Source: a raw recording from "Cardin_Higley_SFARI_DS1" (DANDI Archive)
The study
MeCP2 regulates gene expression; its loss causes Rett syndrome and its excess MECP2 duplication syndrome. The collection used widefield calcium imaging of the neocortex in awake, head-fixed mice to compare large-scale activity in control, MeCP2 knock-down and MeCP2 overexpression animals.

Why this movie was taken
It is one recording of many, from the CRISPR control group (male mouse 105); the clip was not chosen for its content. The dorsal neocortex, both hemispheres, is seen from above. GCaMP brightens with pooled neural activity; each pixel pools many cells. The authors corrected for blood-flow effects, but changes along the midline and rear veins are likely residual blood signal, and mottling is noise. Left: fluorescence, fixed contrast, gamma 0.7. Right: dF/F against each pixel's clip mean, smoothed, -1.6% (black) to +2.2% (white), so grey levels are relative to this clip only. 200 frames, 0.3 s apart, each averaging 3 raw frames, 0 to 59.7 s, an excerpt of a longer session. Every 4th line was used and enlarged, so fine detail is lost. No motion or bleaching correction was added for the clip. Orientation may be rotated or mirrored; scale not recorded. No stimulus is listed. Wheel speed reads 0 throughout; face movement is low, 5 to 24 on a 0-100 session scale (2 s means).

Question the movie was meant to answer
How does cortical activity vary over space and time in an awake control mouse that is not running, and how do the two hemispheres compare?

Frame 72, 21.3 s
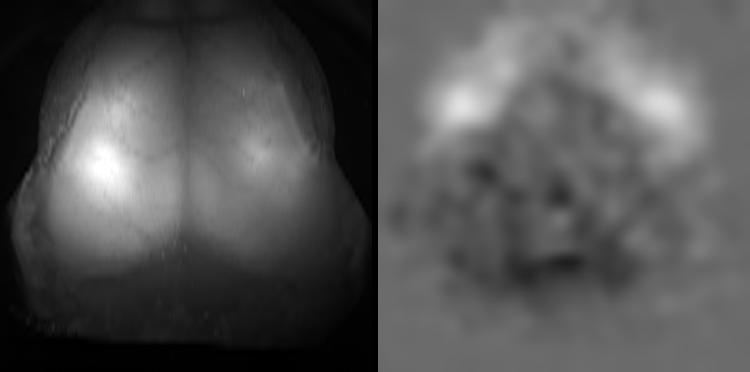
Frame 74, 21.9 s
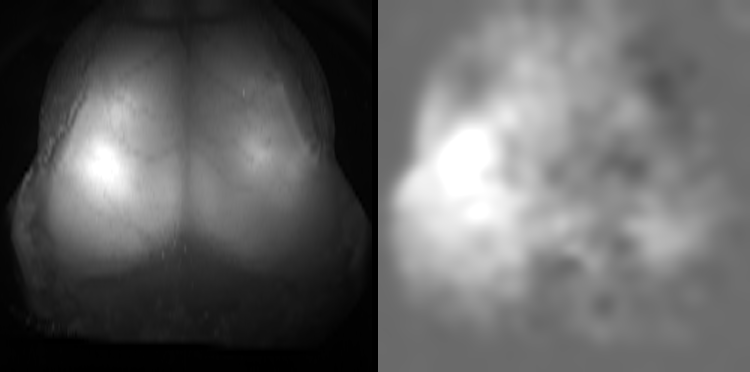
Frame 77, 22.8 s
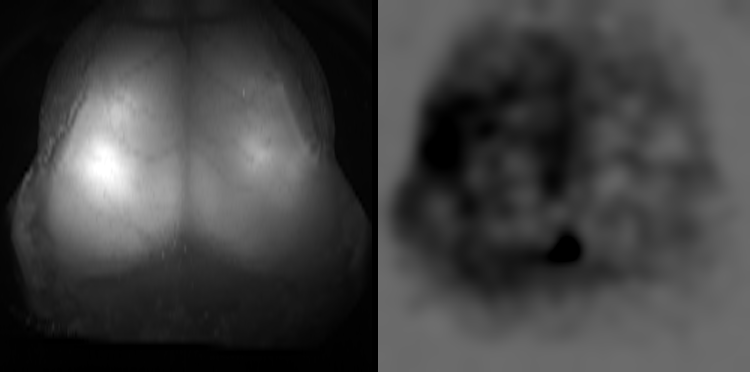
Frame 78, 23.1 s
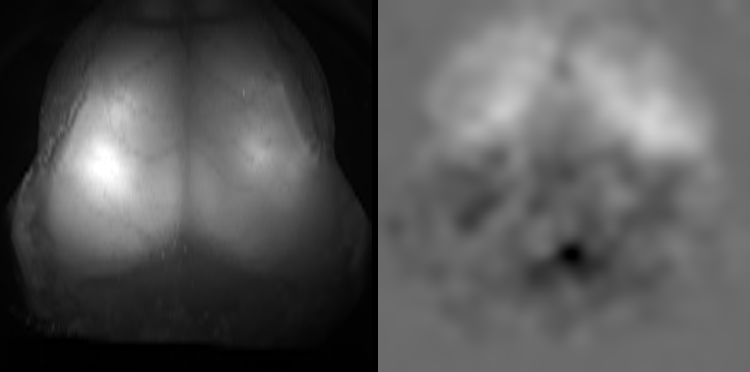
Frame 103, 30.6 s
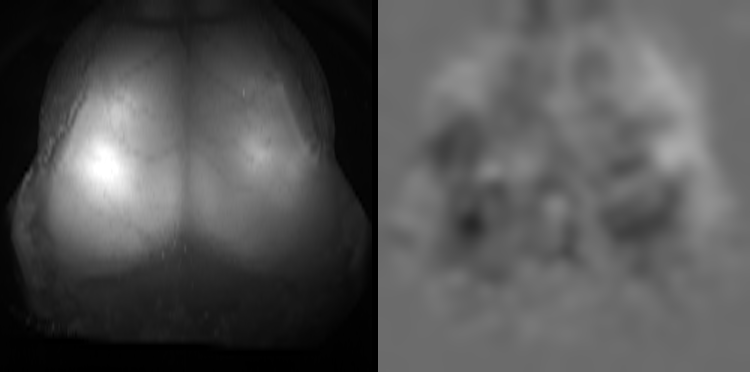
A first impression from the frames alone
Lateral lows appear just before frontal rises, on one side or on both to match, as a possible within-hemisphere seesaw. Seen in frames: at 18.6 s the brighter hemisphere alone has a compact lateral low, and the notes record frontal activity mainly in that hemisphere at 18.9 s. At 47.7 s both lateral patches are deeply low while the frontal rim is starting to rise, and the strong bilateral frontal event follows at 48.0 s. The notes also record lateral lows with a beginning frontal rise at 43.2 s. The reverse arrangement, lateral foci with frontal lows directly in front, is present on both sides at 37.5 and 38.1 s. The notes treat these events separately. Inference: frontal motor activity and neighbouring sensory activity may be reciprocal within each hemisphere, for example by motor-related attenuation of sensory cortex before a small face movement, or by competing thalamic drive. The one-sided case matters because a global brightness or blood change would not easily choose the same hemisphere for both the low and the rise. Few cases were chosen by eye, and broad rises such as 57.0 s break the rule.

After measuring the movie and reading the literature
No regular sensory-motor seesaw in resting cortex
In one minute from a resting mouse, only 10 of 35 dips at the side of the cortex were followed by a rise at the front of the same side, about what chance gives, because the two areas mostly brighten and dim together.

What could not be tested comes first: the full session at 10 Hz, face video aligned to single events, and silencing of motor cortex. Cause and mechanism are therefore untested; the conclusion covers one minute of one resting mouse plus three less well matched clips.

A first reader proposed that lateral cortex (probably face or whisker somatosensory, judged by position only) goes quiet just before the frontal band of the same hemisphere becomes active. The cited pictures are genuine. At 18.6 s only the left lateral patch is low (-0.74%) and the left frontal band leads in the next frame; at 47.7 s both lateral patches are low and a strong bilateral frontal event follows.

They are not the rule. Of 35 separate lateral lows, 10 were followed by a same-side frontal rise within 0.6 s: 7 of 18 left, 3 of 17 right, against 4.6 and 3.7 expected. Of 15 bilateral frontal peaks, 4 followed a lateral low, against 3.1. Same-side signals correlate at +0.39 and +0.48. The left-right difference, which cancels changes shared by both sides, has the same sign in lateral and frontal cortex (+0.45, and +0.28 after 0.3 s), opposite to a seesaw. Planting the rule after 60% of lows is detected; after 30% it is borderline, so a weak rule could be missed.

Several results lean the other way. Before one-sided frontal steps, lateral signal was lower on the rising side in 12 of 17. Left lateral cortex was lower before left frontal jumps than surrogates give, but not significantly (p=0.17, or 0.07 after regression). The most negative windows are somewhat extreme in high-passed data (p=0.02-0.05) but not in raw data (p=0.42).

Most of this follows from selection. A jump starts from a low, and a coupled area tends to be low too. Surrogates with same-time coupling only reproduce the 12-of-17 effect (74% expected) and most of the low before jumps. Inside the chosen windows the correlation is negative (-0.28, -0.24); in all other frames it is positive (+0.29, +0.38).

Other movies agree: 4 of 78 lows were followed by a rise. The overexpression mouse has weak negative values on one side only, after regression. Two rotated movies were not tested.

The nearest paper opened, PMC4909937, already reports positive barrel-motor coupling. PMC10860602 found no effect of motor-cortex input on barrel cortex in spontaneous whisking. Nothing new is established. Smoothing reaches too short a distance to create the coupling; tissue scatter, and blurring of faster leads by 0.3 s averaging, remain possible.

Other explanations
1. Motor-related attenuation of sensory cortex before a small face movement. For: three chosen cases and the left-side lean (p=0.07-0.17). Against: wrong-signed side difference; 10 of 35 lows; no significant relation of face movement (2 s bins) to any ROI (Spearman 0.14-0.26 for bin maximum, p>0.16). Needs 10 Hz face video and silencing; neither could be run. About 8%, mainly as an occasional event.
2. Competing thalamic drive. Same evidence against; cannot be tested here. About 2%.
3. Blood signal or whole-field brightness. Rear-vein signal is strong at frames 159-162, but frame 63 is local and one-sided; may add shared variance. About 5% as main cause.
4. Undershoot after lateral activation. latL is +0.88 at frame 61, before the -0.74 at frame 63; fits that case only.
5. Global-mean removal creating opposition. It lowers the values (near zero), so it would favour a seesaw, not hide one; raw and high-passed traces do not show one.

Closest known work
Nearest: PMC4909937 (passages read): home-cage widefield GCaMP; barrel-cortex seeds show positive long-distance connectivity to motor areas. Same: sign of coupling, head-fixed mice. Differs: water reward and global regression; no lag or side test in the passages read.
PMC5328594 (passages read): barrel-neuron spikes go with barrel and motor activation, then return to baseline or 1-2 s depression. Same: co-activation. Differs: spike-triggered.
PMC10102016 (passages read): whisker motor cortex gates distractor encoding in S1. Same: the suppression idea. Differs: trained task with stimuli.
PMC10860602 (passages read): inhibiting wM1 axons did not alter wS1 activity in spontaneous whisking; thalamus and wS2 mattered. Speaks against the first mechanism.
PMC8253780 (abstract opening only): interhemispheric correlation falls during whisking.
Left as new: nothing established.

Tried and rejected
First ICA display was mis-scaled and blank, redone in a check, where lateral and frontal patches separate on each side. Tested raw, high-passed and regressed traces, ROI shifts, event averages, two surrogate types and planted positives. The phase-randomised surrogate preserves lagged linear relations, so alone it cannot exclude a linear seesaw; a check was added for that. Single positive tests (latL lows to frontR; latL-frontR partial at +0.3 s) are cross-hemisphere or left-only and uncorrected. No repeated frames (minimum mean frame difference 7.5 grey levels); 0.16% of pixels at white, 0.19% at black. Not run: full-rate whole session, aligned face video, silencing.

